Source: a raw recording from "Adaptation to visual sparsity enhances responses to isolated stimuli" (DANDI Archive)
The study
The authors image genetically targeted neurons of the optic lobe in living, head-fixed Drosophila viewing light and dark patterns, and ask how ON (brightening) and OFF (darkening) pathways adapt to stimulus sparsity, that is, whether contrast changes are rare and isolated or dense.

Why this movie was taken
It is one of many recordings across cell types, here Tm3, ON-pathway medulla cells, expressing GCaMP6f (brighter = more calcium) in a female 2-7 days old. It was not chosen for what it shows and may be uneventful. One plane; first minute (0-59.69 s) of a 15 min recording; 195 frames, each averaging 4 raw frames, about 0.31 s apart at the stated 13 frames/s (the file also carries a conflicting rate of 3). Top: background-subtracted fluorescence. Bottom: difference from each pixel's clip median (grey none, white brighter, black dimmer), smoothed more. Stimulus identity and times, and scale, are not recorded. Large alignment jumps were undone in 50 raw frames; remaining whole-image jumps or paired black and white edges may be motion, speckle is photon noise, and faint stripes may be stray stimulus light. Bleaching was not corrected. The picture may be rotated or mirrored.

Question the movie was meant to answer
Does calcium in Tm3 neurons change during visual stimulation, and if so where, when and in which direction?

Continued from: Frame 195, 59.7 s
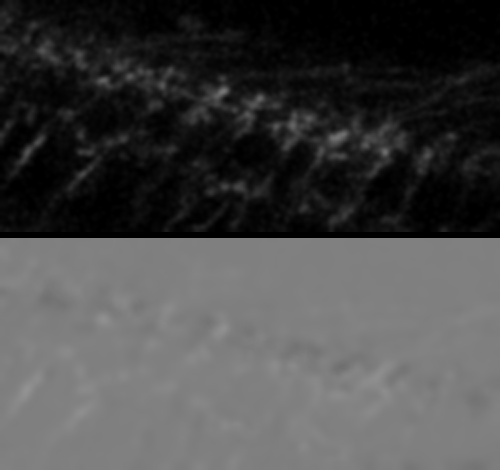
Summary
Tm3 neurons relay brightening through the medulla. In earlier work, ON responses in Tm3 have the opposite sign to L1, through glutamate-gated and GABA-gated inhibition spread over several synapses (PMC6845231), and Tm3 excites T4. Here calcium rises and falls in a row of arbors spanning many columns, probably the M9/M10 output layer, with second branches following along slanting neurites.

After an uneven early response (0.3-4 s), the row fires seven wide transients about 2.05 s apart, peaking from 4.3 to 16.6 s; at 14.5 s every stretch of the row is raised. The rhythm then ends, and separate small groups of columns respond at about 20-26 s. Calcium then sweeps along the row four times, taking about 1.5 s each: one way at 27.0-28.6 s, the reverse at about 37.7-40.3 s (slowest in the first columns) and 46.1-48.0 s, then the first way again at 55.8-57.5 s. Quiet or weak local activity separates the sweeps (37.2 s), and the row is quiet at 59.7 s. Brief, column-ordered responses most likely follow wide and then moving brightenings.

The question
Yes for a change, and vision very likely causes it. Tm3 calcium mainly goes upward: transient rises in arbors, second branches and neurites, followed by return toward rest. It changes row-wide at 4.3-16.6 s (14.5 s shows it best) and column by column in the sweeps (48.0 s shows one end strongly active and the other quiet). Two other Tm3 flies show the same seven transients at the same times in their first minute, and responses close to all four sweeps, which points to a shared stimulus rather than an intrinsic rhythm. Dips below median are small and mostly fit rest, tissue shift or focus drift, except perhaps those just ahead of a sweep.

Without stimulus records, the movie cannot confirm ON selectivity or test adaptation to sparsity. Within the seven transients the step from trough to peak does not decline. If the true frame rate were 3 per second, all intervals would be about four times longer.

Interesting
1. Nearly all columns respond two to three times more strongly to a sweep (48.0 s) than to the row-wide event (14.5 s). Wide stimulation may recruit surround inhibition, or rest between sweeps may restore gain. Moderate confidence in the difference, low in the cause: contrast is unknown and frames may miss peaks. Vary stimulus size and interval independently at fixed contrast, with faster imaging.

2. Long thin fibres opposite the second branches carry calcium during sweeps, over columns that are not themselves active. They are probably axons slanting into the second optic chiasm toward the lobula, because the layers match the side far from the cell bodies in another Tm3 fly. Cell-body fibres remain possible. Moderate confidence that they belong to Tm3 cells, lower for identity. Trace sparsely labelled cells in a volume and image arbor and fibre together.

3. Columns ahead of the front are often a quarter to two-fifths dimmer than the quiet row near 43 s (27.1, 56.0-56.3 s), then respond strongly. They could be actively inhibited by neighbours or a preceding dark region. Low confidence, because focus drift could do the same and of two other flies only one shows a similar dip, before the last sweep. Measure voltage during edges of known polarity, with glutamate-gated (GluClα) and GABA-gated (Rdl) channels removed singly and together, since losing GluClα in Tm3 alone leaves ON responses intact (PMC6845231).

